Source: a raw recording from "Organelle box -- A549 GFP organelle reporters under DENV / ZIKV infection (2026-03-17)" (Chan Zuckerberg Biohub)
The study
Live A549 human lung adenocarcinoma cells, each well carrying one GFP-tagged organelle marker, were imaged in 3D every 6 h on a spinning-disk confocal in two uninfected wells, one Dengue-virus well and one Zika-virus well.

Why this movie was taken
It is one of 17 uninfected control fields for this marker (wells A5 and B5; this one is B5), for comparison with 9 Dengue and 9 Zika fields. It was not chosen for what it shows, and fields of one well may overlap. Left: GFP-tagged G3BP1, listed as a stress-granule marker, as a maximum projection that may not span the cells' whole depth; gamma 0.7, fixed contrast, brightest parts can saturate. Right: label-free phase of the same field, one plane, reconstructed from brightfield. 0.353 µm per pixel. Five frames, at 0, 6, 12, 18 and 24 h after the first; the archive says only that filming began a few hours after virus was added to the infected wells. Cells can move, divide or detach unseen between frames. No correction for bleaching, drift or focus was added.

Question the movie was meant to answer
Without virus, how are the G3BP1 signal and its distribution, and the number, shape and arrangement of the cells, at each time point over 24 h, and does any of these change?

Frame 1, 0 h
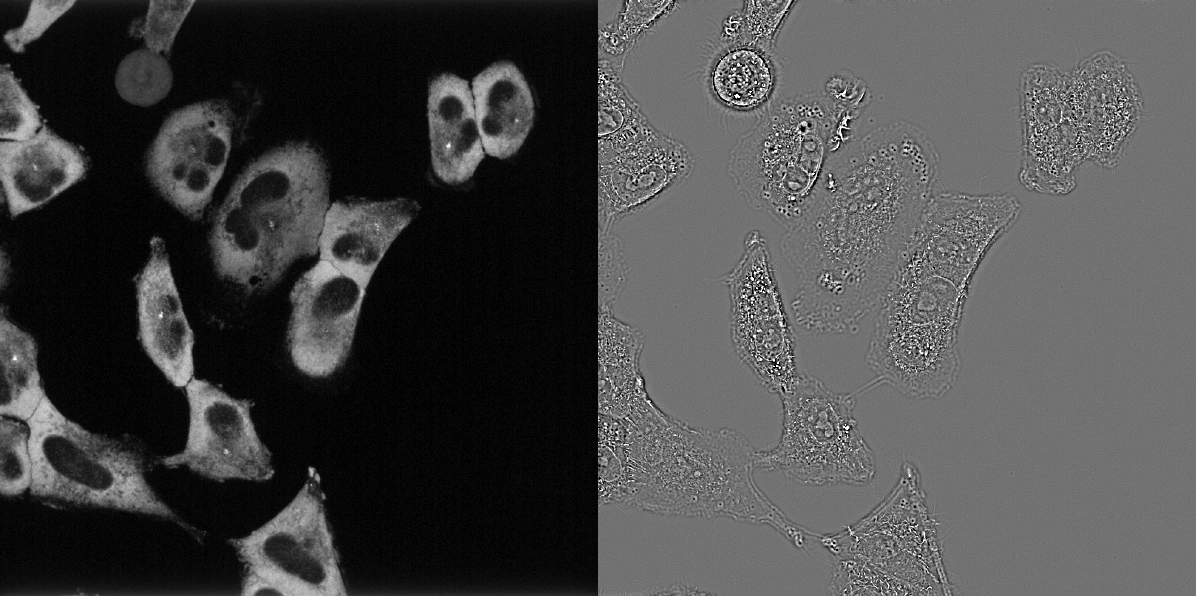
These A549 lung carcinoma cells are unstressed by the usual G3BP1 criterion. G3BP1 is an RNA-binding protein that normally stays dispersed in the cytoplasm. In other work, when stress stalls translation, released mRNA drives G3BP1 to condense with it into many stress granules. Flaviviruses are reported to interfere with this response, so this uninfected field shows what the tagged protein and cells do without virus.

Here G3BP1-GFP fills the cytoplasm almost evenly and is largely excluded from nuclei, leaving them as dark ovals. Several cells carry just one or two small bright foci, often beside the nucleus. That is too few for a typical stress-granule response; they could be small constitutive condensates, or tagged protein gathered near the centrosome, but the marker alone cannot say.

The culture is sparse, with cells in small groups beside open substrate. Most are spread and adherent, and some extend tapered processes toward neighbours. Nuclei vary: one very large, dimmer cell has lobed or multiple nuclear profiles, and its neighbour has several, suggesting failed divisions or abnormal mitosis, plausible in a cancer line. One cell is round, with dim, uniform G3BP1 and no dark nucleus, so it is probably in mitosis, although detachment or death is possible.

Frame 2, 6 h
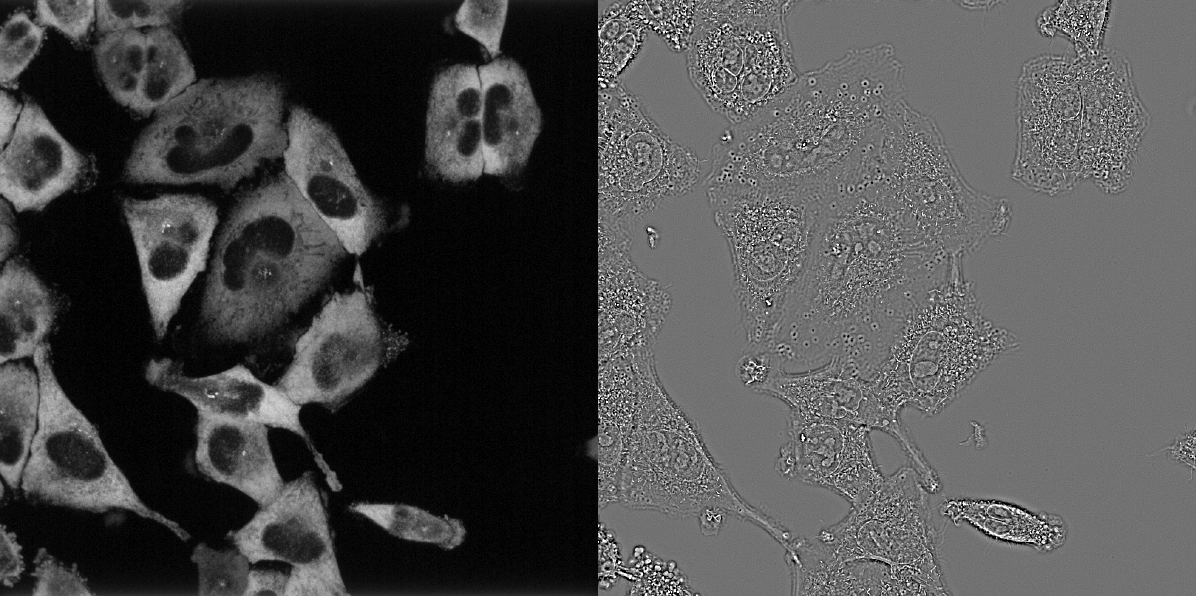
The round cell has probably divided. Where it sat at 0 h there are now two abutting cells, split by a straight boundary, each with its own lobed nucleus and both dimmer in G3BP1 than most neighbours. That is the arrangement expected of daughters respreading after cytokinesis, so it favours the mitotic reading at 0 h, although the division itself fell between frames. The multinucleate neighbour is instead probably the dim cell beside the giant, which shares its droplets and moderate G3BP1 level and now shows a long, curved nuclear outline with a side lobe.

Elsewhere the culture is still unstressed but busy: its cells crawl, spread and make new contacts, and more of them occupy the field, through division and probably entry from outside. The central group is now joined to cells below, one with a long tail that probably marks migration.

G3BP1 stays diffuse in the cytoplasm. The large lobed-nucleus cell is dimmer, plausibly because it has flattened, and thread-like gaps in its G3BP1 signal are probably mitochondria or other organelles excluding the protein. Its small cluster of foci sits in the hollow of its nucleus, where centrosomes often lie, modestly favouring the pericentrosomal idea. Foci elsewhere remain few. The dots fringing one cell's edge are more likely fine protrusions containing cytoplasm than stress granules.

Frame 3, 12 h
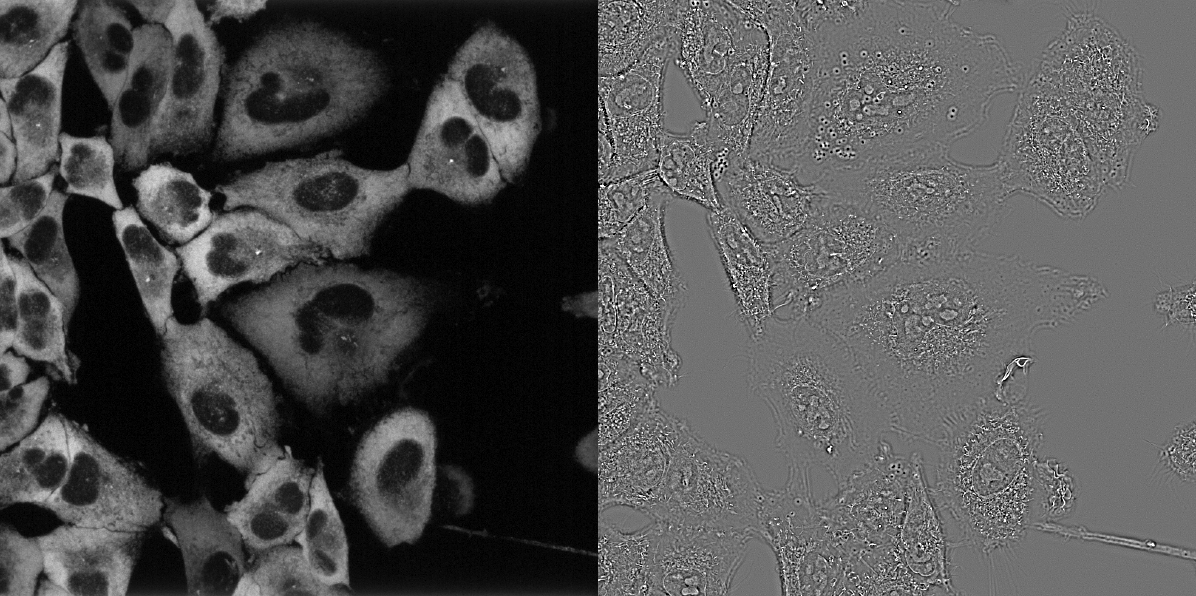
The uninfected cells keep rearranging and filling the field without condensing G3BP1 into stress granules. More cells now crowd one side, and a cell of the central group has extended to touch the formerly separate pair, which has itself shifted and turned while staying joined. Two compact, brighter cells among the crowd could be recent daughters or simply thicker, less spread cells; no division was caught. The slender cell near the lower group is gone from its place and a broad oval cell lies nearby, plausibly the same cell after spreading.

The lobed-nucleus giant can be recognised again, with its dim foci still in the nuclear hollow. That recurrence, and a single bright focus facing the nuclear indentation of a smaller cell, strengthens the pericentrosomal reading, though a centrosome marker would be needed to confirm it. Elsewhere foci remain few and G3BP1 diffuse, so migration and crowding alone have not triggered a visible stress response.

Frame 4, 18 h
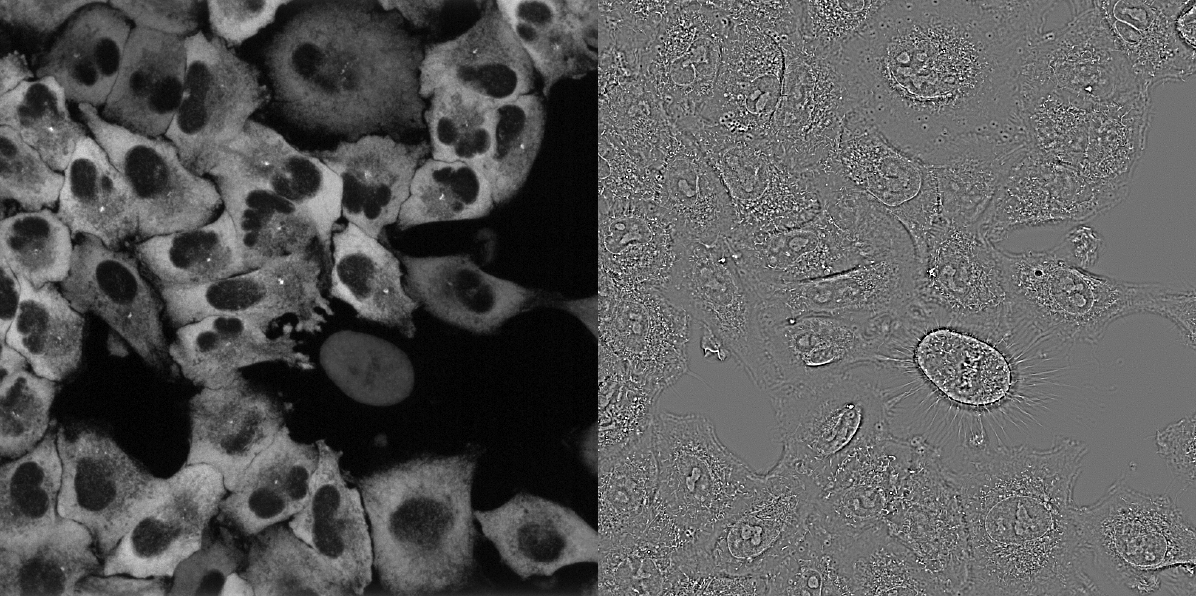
The event of this interval is probably the lobed-nucleus giant entering mitosis. Where it lay spread at 12 h there is now a large, smooth oval cell, about 33 µm long, with similarly dim G3BP1, and phase shows thin fibres radiating from it, like the retraction fibres that rounding cells leave on the substrate. It has no dark nucleus, as expected once the nuclear envelope breaks down. Its G3BP1 is nearly uniform except for a faint band of exclusion, roughly 13 µm long, lying across the cell's middle at right angles to its long axis. Phase shows coarse texture in the same place, so the band is probably a metaphase plate; a smaller gap to one side could be chromosomes not yet aligned. The identity match with the giant is inferred, and no division is seen. The state resembles that of the round cell at 0 h.

The giant's foci are not visible in the rounded cell. They may have dissolved, as some condensates do in mitosis, or lie outside the projection, so they neither confirm nor rule out a centrosomal position.

Around it, the population is denser and packed into broader contacts, through movement, entry or unseen divisions. Many interphase cells show one small focus beside the nucleus, but G3BP1 otherwise stays diffuse, without a stress-granule response.

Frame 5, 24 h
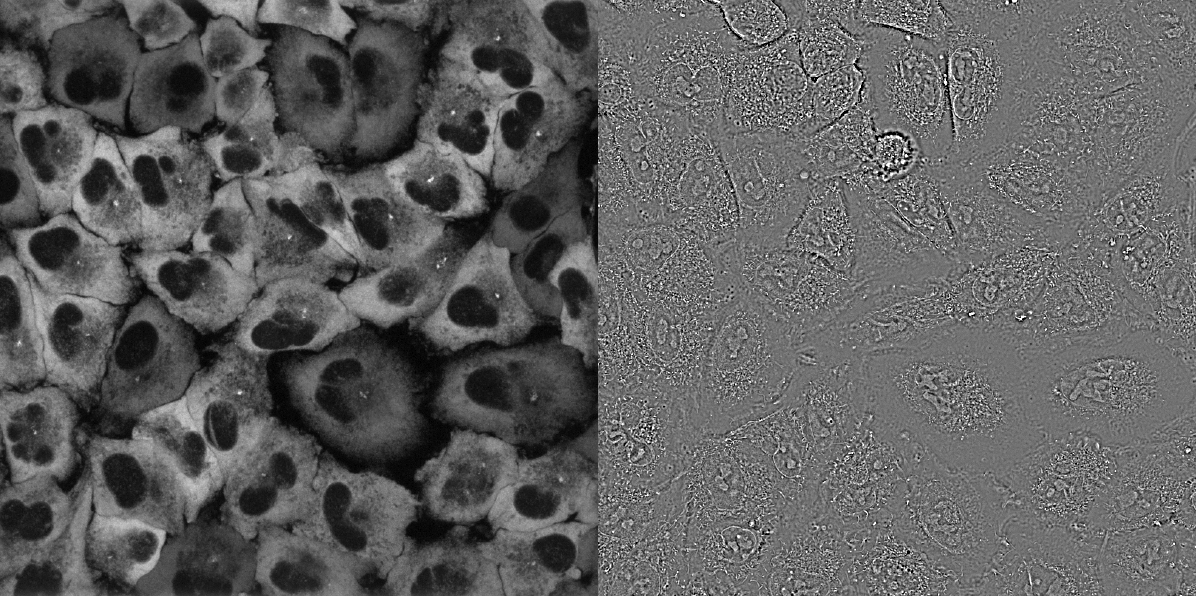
The rounded giant has probably completed mitosis. Its oval body and bare surroundings are gone, replaced by two large, spread cells side by side with similarly dim G3BP1. That strengthens the mitotic reading. The right-hand cell is less likely to be one of the dim neighbours seen near the field's edge at 18 h, because two smaller dim cells still lie there. One of the pair has a cleft nucleus and the other a small separate dark body that may be a micronucleus, so abnormal chromosome segregation is possible.

Each of the two has a small G3BP1 cluster beside its nucleus. If they are daughters, the foci reformed or came back into view after division, again consistent with a pericentrosomal position. Higher up, the other large dim cell, the one with the curved nucleus, has likewise been replaced by two abutting dim cells with a straight boundary between them, probably another unseen division.

Proliferation and spreading, perhaps with entry, have nearly closed the sheet. G3BP1 otherwise remains cytoplasmic and diffuse, so over 24 h the population grows denser without a visible stress-granule response.

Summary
G3BP1 is a cytoplasmic RNA-binding protein. In other work, stalled translation drives it to condense with mRNA into many stress granules (PMC10824102). These uninfected A549 cells showed no such response in any of the five frames: G3BP1 stayed diffuse and largely outside nuclei, with only one or a few small foci, often perinuclear, in some cells. The same marker can report granules here: in one Zika-infected field, bright foci rose from about 20 to nearly 390 over the same 24 h, against about 13 to 27 in this denser-growing control.

The population changed much more than the marker. At 0 h it was sparse, with small groups beside open substrate. By 6 and 12 h the cells had moved, changed shape and joined neighbours, and by 24 h they formed a nearly closed sheet.

Division contributed. A dim, round cell at 0 h was replaced by 6 h by two abutting cells. A dim, lobed-nucleus giant, spread at 0–12 h, was apparently replaced at 18 h by a rounded cell with retraction fibres, no dark nucleus and a probable metaphase plate, and at 24 h by two dim, spread cells. A second large dim cell was likewise replaced by two between 18 and 24 h. All three divisions are inferred, because the 6 h gaps hide them.

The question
Largely answered for this field. G3BP1 distribution is clear at the sampled times: diffuse and cytoplasmic in all five frames, without widespread granules, although brief granules between frames would be missed. Bright foci did not increase per area covered by cells. Typical cytoplasmic brightness fell by only about 10% over 24 h; two other control fields stayed flat or rose, so this is no consistent trend, and cells differ widely. Bleaching was not corrected.

Cell number rises from roughly 20, including partial cells, at 0 h to about 50–60 at 24 h. One doubling would not account for this, so entry into the field probably adds to proliferation; no large stage shift is evident. Cells go from separate and often tapered (0–6 h) to mostly packed and polygonal (18–24 h). One field cannot represent all the controls.

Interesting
1. Single G3BP1 foci recur beside nuclei, including in the giant's nuclear hollow at 0–12 h. They could be centrosome-associated condensates or tag aggregates. Perinuclear recurrence is fairly certain; centrosomal identity is not. Test with pericentrin and endogenous G3BP1 staining, other stress-granule proteins, and cycloheximide, which inhibits typical stress granules.

2. Lobed, multiple or fragmented nuclei are common, and a giant with such a nucleus probably divided. The apparent daughters of the round cell each have a lobed nucleus at 6 h, and a dim pair in the same area, probably the same cells, still has lobed nuclei at 24 h, so the shape may arise at mitotic exit and persist. Polyploid cells may therefore keep proliferating, perhaps with missegregation. Abnormal shapes are clear, ploidy is unknown, and division is likely but unseen. Test with a histone reporter at 5-min intervals and DNA-content measurement in the parental line.

3. Dimness seems to persist: the round cell, the dim giant and the other large dim cell were each replaced by two relatively dim cells. This could reflect inherited low expression, or dilution of the tagged protein in large cells, though the round cell was not a giant. Confidence is moderate, because lineage is inferred. Test by tracking lineages with volume-corrected GFP and a second cytoplasmic marker.

